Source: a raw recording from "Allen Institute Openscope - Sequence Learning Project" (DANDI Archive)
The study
Head-fixed mice on a running wheel passively watch three 2 s greyscale natural movie clips (A, B, C) while two-photon microscopy images four visual cortical areas at two depths each. Random-order sessions come before and after training in the fixed order A-B-C. The project asks whether cortical neurons come to predict a learned sequence, and whether this is common to several areas.

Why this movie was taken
It is one of many recordings, not chosen for what it shows. Awake male mouse 695164 (139 days, Cux2-CreERT2;Camk2a-tTA;Ai93) is 4 min into a training session, with no earlier one on record (repeats 41-51 of 500). Anteromedial visual cortex (AM), 245 µm deep. GCaMP6f in upper-layer excitatory neurons brightens when a cell fires. Left: fluorescence, fixed contrast. Right: dF/F against each pixel's median in this clip, black 0% to white +26%; flickering speckle is noise. Clips run back to back, changing every 2 s (C at 0.8 s, A at 2.8 s, B at 4.8 s, and so on). Mean running speed per 3 s is 20-47 cm/s. 142 frames over 59.32 s, about 0.42 s apart, each averaging 4 raw frames; motion-corrected, cropped, shrunk and smoothed; 1.17 µm pixels. Brief events are blurred, and steady activity is hidden in dF/F.

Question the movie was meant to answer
Does any cell's fluorescence change during the clip, and if so, does it relate to the movie clips or running?

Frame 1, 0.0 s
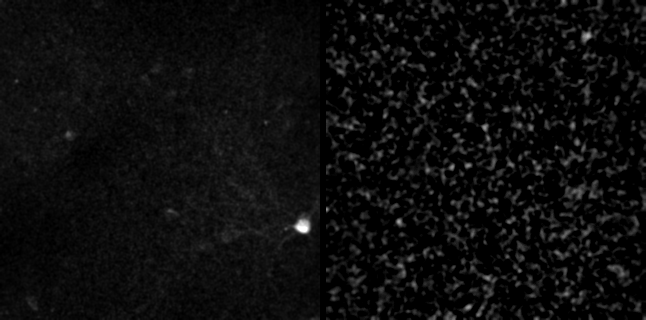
The tissue is anteromedial visual cortex (AM), a higher visual area, imaged 245 µm down, at a depth where upper-layer excitatory neurons are expected. These cells combine feedforward visual input with feedback and with running- and arousal-related signals. When one fires, calcium enters through voltage-gated channels and binds GCaMP6f, which brightens within tens to hundreds of milliseconds and dims over several hundred more. Single spikes may therefore be lost here, while bursts should survive. The mouse is running and clip B is on screen, with C due at 0.8 s. The test is whether any cell brightens at a fixed point in the A-B-C cycle, which would suggest visual drive, or instead follows running.

At this moment the network looks mostly quiet. One neuron has a very bright soma and thin processes, probably dendrites, but it does not stand out in dF/F, so it is near its own median. That brightness could reflect high expression, sustained calcium or poor health, and one frame cannot separate these. Most other cells are barely visible, as expected when GCaMP6f neurons sit at low resting calcium. A faint, roughly soma-sized dF/F patch up and to the side of the bright cell may be weak activity, but it barely exceeds the noise.

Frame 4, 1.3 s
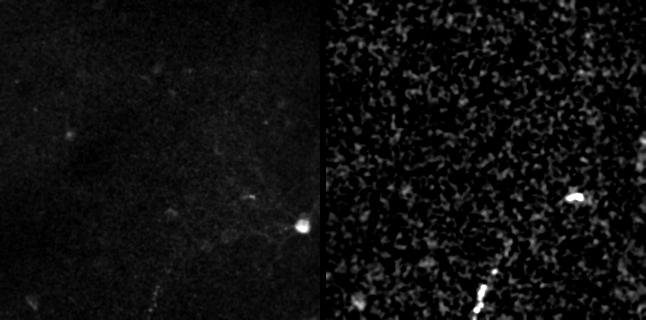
Two structures become active within the first 0.4 s: a short, elongated profile near the very bright neuron and a thin, beaded process at the lower edge. Both rise fast, strengthen by 0.8 s and remain bright at 1.3 s. Sustained or repeated spiking, plus GCaMP6f's slow decay, would explain this. The first sits where the faint patch was at 0.0 s, so that patch may have been its onset.

The beaded process is probably a dendrite or axon of a neuron whose soma lies outside this plane, filled with calcium by spikes; the elongated profile could be a dendrite or the edge of a soma. Their shared onset suggests one cell or common input, but one event cannot decide. The bright neuron's soma shows no matching dF/F rise.

Both began during late clip B, so clip C did not trigger them. A weaker soma at lower left brightens at 0.8-1.3 s, nearer C's start, but repeats are needed to link any of this to clips or running.

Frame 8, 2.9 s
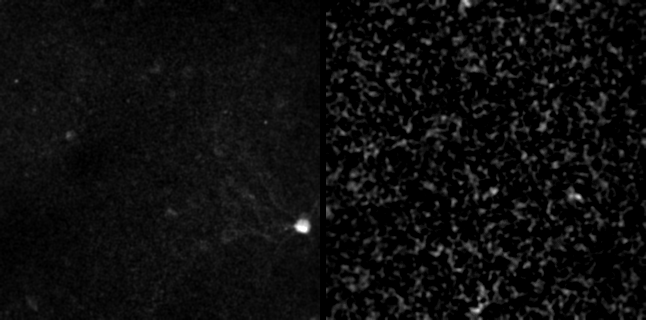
Calcium is clearing from the two structures that fired first, while a different neuron fires briefly. The elongated profile and the beaded process stay strong to about 1.7 s, then fade together and are weak by 2.9 s. That matching decline fits one cell or shared input, though the same indicator kinetics alone could produce it. The fade takes about a second, longer than expected after a single spike, so a burst or tapering firing is likely; dF/F clips at +26%, so the true peak is hidden. At 1.7 s the profile extends into a shallow arch, which favours a dendrite over a soma edge.

The lower-left soma has already gone quiet. A soma-sized patch at upper right rises by 1.7 s, dims at 2.1 s and is gone by 2.5 s, probably a short burst about 0.9 s into clip C. Running continued throughout, so it does not obviously explain such scattered timing. Clip A has just begun; a top-edge spot at 2.9 s needs confirmation.

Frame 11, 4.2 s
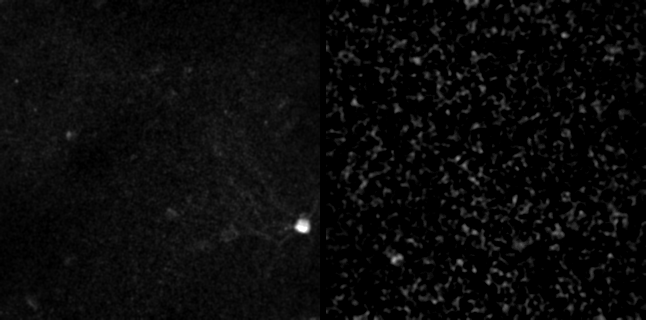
The first two active structures finish clearing calcium as a different cell fires near the start of clip A. The top-edge spot is confirmed: weak at 2.9 s, strong at 3.4 and 3.8 s, nearly gone by 4.2 s. That is probably a short burst followed by calcium extrusion and GCaMP6f decay. Its rise begins close to A's onset at 2.8 s and peaks about 0.6 s in, so it could be a response to the scene change, but one event cannot show that. The field edge cuts it off, so soma and dendrite cannot be told apart.

A soma at lower left rises modestly at 3.8 s and holds that level at 4.2 s, about 1-1.4 s into A, with a dim cell body also brighter in fluorescence. It lies about 70 µm from the lower-left cell active at 0.8-1.3 s, so it is a different neuron. The very bright neuron still shows no dF/F change. Activity remains sparse and staggered despite continued running, which argues against one shared locomotion-driven surge here.

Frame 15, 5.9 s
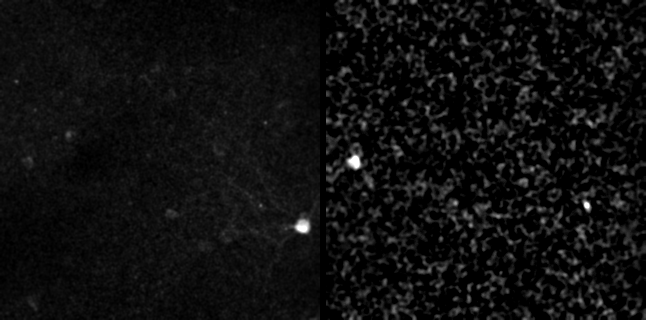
Three different structures become active in turn as clip B takes over at 4.8 s, while the lower-left soma is already back to baseline by 4.6 s. A soma on the right side rises by 5.0 s, strengthens at 5.5 s and is gone by 5.9 s, probably a short burst early in B. It lies almost 90 µm from the upper-right cell that fired in C at 1.7 s, so these are two neurons, and its firing says nothing about that cell's clip preference.

A compact spot near the very bright neuron appears at 5.0 s and stays strong through 5.9 s. It is too small for a soma, and may be a bouton or a dendrite crossing the plane. It lies near that neuron's processes, but the neuron's soma shows no dF/F change, so ownership is unclear; a slight focus shift could contribute.

A left-side soma brightens abruptly at 5.9 s, about 1.1 s into B, and is visible in fluorescence too. Such staggered onsets still look like cell-specific firing rather than a shared running signal.

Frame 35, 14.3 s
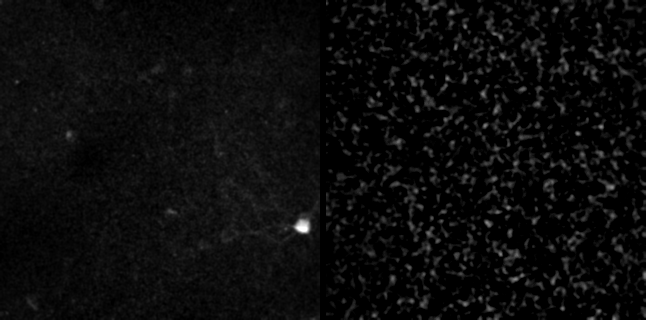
Several of the same neurons now fire again, some at the clip phase they used before. The left soma is gone by 6.7 s and the compact spot decays by about 8 s. The upper-right soma from 1.7 s fires strongly at 7.6-8.0 s and again at 13.9 s, each about 0.8-1.2 s into C, so it has answered all three C presentations so far; a weaker burst at 11.8-12.2 s, 1 s into B, shows that C is not its only drive. A small spot at 13.5 s lies about 50 µm from it and is a different structure.

The top-edge structure that fired as A began at 2.8 s also repeats: it is strong from 8.8 s, right at A's onset, to 9.7 s. A second top-edge soma, about 50 µm along the edge, is weakly active with it, then fires far harder at 10.9-11.8 s in B and decays into early C.

A patch at the lower edge brightens at 10.1-10.5 s, late in A, and a beaded process running toward it is active at 10.5-10.9 s; the process may be an axon or dendrite carrying spike-evoked calcium. The right-side soma from 5.5 s fires again early in B, from 11.4 s, and fades through 12.6 s.

By 14.3 s no cell stands out. Phase repeats favour visual drive of particular cells, while the staggered timing still argues against a running-driven surge.

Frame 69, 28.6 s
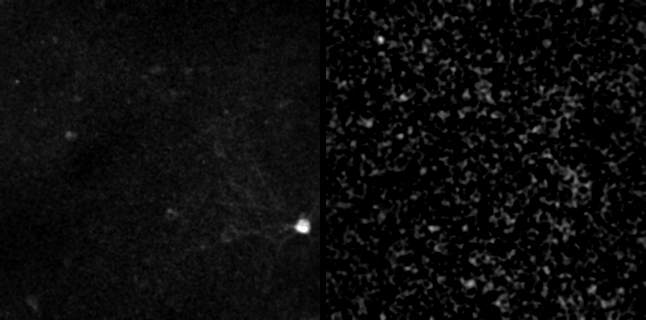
The left soma gives this interval's longest activity, while cells that had followed the clips fall quiet or weaken. It brightens at 17.7 s, about 0.9 s into B, stays above baseline for some 2.5 s with a second peak at 19.8-20.2 s in C, and fires again more weakly at 23.1-23.6 s. That is too long for one brief burst, so repeated spiking is likely; spanning B and C, it is not tied to one clip feature.

The upper-right soma stays silent in C at about 20 and 26 s and is only weakly active at 23.6-24.0 s, in B. The top-edge structure still rises as A begins at 14.7 and 20.6-21.0 s, but at under half its earlier strength, and only weakly at 27.3 s. A second top-edge soma, about 100 µm away, rises with it at the first two of these. Running is slowest here, falling to 20-29 cm/s from 15 to 27 s, so lower arousal may reduce visual gain in some cells while the left soma is released or driven, but one slow stretch cannot establish that.

A broad patch below the bright neuron at 22.7 s suggests fine processes or an out-of-focus soma. At 26.1-26.5 s, late in C, a slanting string of spots may be beads along one neuron's process; it vanishes by 26.9 s, so a momentary focus shift is also possible. By 28.6 s, late in A, no soma stands out.

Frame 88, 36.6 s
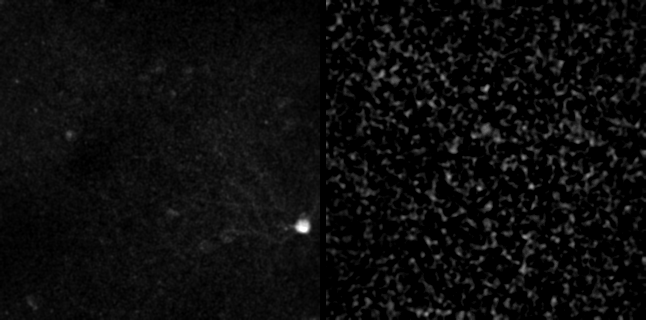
Two neurons resume their earlier clip timing as running returns to 31-45 cm/s. The upper-right soma begins to brighten at 31.6 s, about 0.8 s into C, is strong in dF/F and visible in raw fluorescence at 32.0 s, and is gone by 32.8 s, probably a short burst followed by calcium clearance. The same soma fired at this phase of C at 1.7, 8.0 and 13.9 s and missed the two C presentations before this one, so a C feature probably drives it unreliably. It also flickers weakly in B.

The top-edge structure is already strong at 32.8 s, just as A begins, peaks by 33.2 s and fades through 33.7 s. It is the same structure that rose near A's onset in each earlier A, so this is its sixth consecutive rise at the C-to-A change. Each frame pools about 0.4 s, so a fast response to A's first images and firing that starts at the very end of C remain possible; anticipation is untested.

The right-side soma fires weakly at 29.4 s, early in B. A small spot at 35.3 s lies about 30 µm from it and lasts one frame. By 36.6 s, late in B, AM is quiet again, with no rise in the very bright soma and no shared activation.

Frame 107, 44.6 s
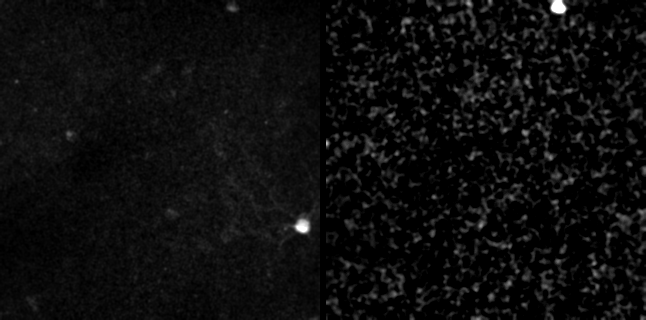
AM now shows three identified neurons firing in turn, two of them at familiar clip phases. The upper-right soma gives a single-frame burst at 39.1 s, 0.3 s into A, after only a slight rise in the preceding C. It then fires at 43.8 s, 1 s into C, the phase it used at 1.7, 8.0, 13.9 and 32.0 s. C therefore drives it often, but not on every repeat and not exclusively.

The right-side soma peaks at 41.2 s, 0.4 s into B, stays active through 42.5 s and is gone by 42.9 s, probably a burst or tapering firing followed by calcium clearance. The same cell fired early in B at 5.5, 11.4 and, weakly, 29.4 s, but missed B at 16.8, 22.8 and 34.8 s.

A top-edge soma brightens at 44.2 s and is very strong in fluorescence and dF/F at 44.6 s. Its rise starts 0.6 s before A, so A did not trigger it. It lies about 100 µm from the structure that fires at A's onset, so it does not bear on that cell's timing. It rose more weakly around earlier C-to-A changes, at 15.1 and 21.0 s, so late-C content, anticipation and chance remain open. The A-onset structure itself stayed silent at 38.8 s, its first miss, and is just beginning to rise at 44.6 s. Sequential firing during continued running still argues against a shared locomotion surge.

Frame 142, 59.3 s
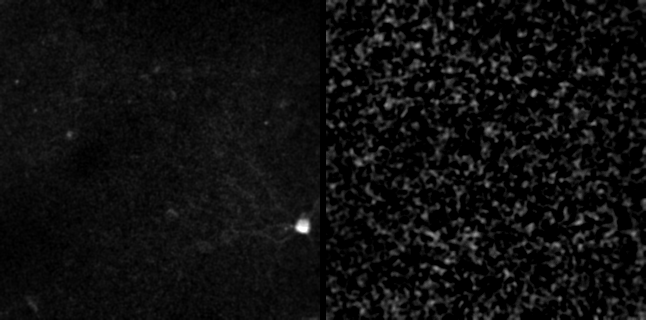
AM ends the minute with one structure still following clip A closely and others firing less regularly. The top-edge structure is strong at 45.0, 50.9-51.3 and 56.8-57.2 s, each time within about 0.6 s of A's onset. It has now risen at nine of ten A onsets, strongly at six, and hardly at all elsewhere, which makes it the best candidate for a visually driven or sequence-driven cell. The other top-edge soma, active at 44.6 s, only decays through 45.4 s.

The upper-right soma fires strongly at 56.0 s, 1.2 s into C, after staying silent in C at about 50 s and rising modestly at 54.3 s in B. The right-side soma is more promiscuous: it fires at 45.9 and 50.9-51.7 s in A, early in B at 47.1 s, and from 53.4 to 54.7 s through B, so its B preference is loose.

The lower-edge patch is active at 46.3 and 52.2 s, about 1.5 s into A, close to its phase at 10.5 s. An upper-left spot at 58.1-58.5 s and a patch at 58.5 s follow late in the final A, and a small spot fires at 58.9 s as B begins.

Cells clearly change, and at least two are locked to a clip phase. The mouse never stops, so running could still set excitability; synchronous surges are absent. The very bright soma shows no clear dF/F rise.

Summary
AM's upper-layer excitatory neurons combine visual input with feedback and running-related signals. When they spike, calcium enters and GCaMP6f brightens, then fades as calcium clears; single spikes are probably missed, as in other recordings from this mouse line (PMC8060029). Here cells fire sparsely, with no shared surge. An elongated profile and a beaded process near the lower edge are active together from about 0.4 to 1.7 s, then fade.

A few sites then fire repeatedly. A top-edge structure rises as A begins, strongly near 3.4, 9, 33, 45, 51 and 57 s, more weakly near 15, 21 and 27 s, and not at 39 s. An upper-right soma fires about 1 s into C near 1.7, 8, 13.9, 32, 43.8 and 56 s. A right-side soma, almost 90 µm away, fires mostly in B, strongest at 41.2 s, but also in A. A left soma fires for about 2.5 s from 17.7 s. The very bright soma shows no clear rise.

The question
Yes, cells change, and some changes follow the clips. The top-edge structure rises at nine of ten A onsets and hardly at all elsewhere; the upper-right soma answers six of ten C presentations, with weaker events in B and one in A. Both exceed what shuffling activity within each 6 s cycle gives by chance. In a random-order recording of the same field five days later, the matching upper-right site again responds more during C than during A, B or grey, though weakly, so C's content probably drives it, not sequence position alone. The top-edge structure lies outside that recording, so response to A and anticipation of A remain unseparated.

Running varies from 20 to 47 cm/s but never stops. Overall activity does not track it. The upper-right soma fails in C during the slowest stretch (15-27 s), the top-edge structure weakens, and the left soma fires most. That hints at cell-specific gain, but clip time and speed are tangled. In other work AM cells correlate with running in both directions, negatively on average (PMC8967903).

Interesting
1. The top-edge structure may respond to A's first images or predict them. I am confident of its phase, not of the cause, because 0.4 s frames cannot resolve which side of the boundary the spikes fall on. Use unaveraged frames over all 500 repeats, and compare A after C with A after other clips or grey in the random-order sessions.

2. The upper-right neuron skips C near 20, 26 and 50 s and barely responds at 38 s. Arousal, gaze or adaptation could gate it; the failures at 38 and 50 s came at 31-37 cm/s, so slow running is not sufficient as an explanation. Compare single-trial responses with pupil, eye position and running.

3. The elongated profile and beaded process probably belong to one neuron, or share strong input. They rise together once here, and in two later recordings of this field every clear event in one appears in the other, six more in all. A z-stack tracing would decide.

4. The very bright neuron keeps high fluorescence and visible dendrites throughout without a clear somatic transient. It is still present with similar dendrites four and five days later, and its soma rises by about 10% in the later training session, which makes imminent death less likely. High expression or raised resting calcium remain guesses; a check for nuclear filling and a lifetime calcium reporter would help.

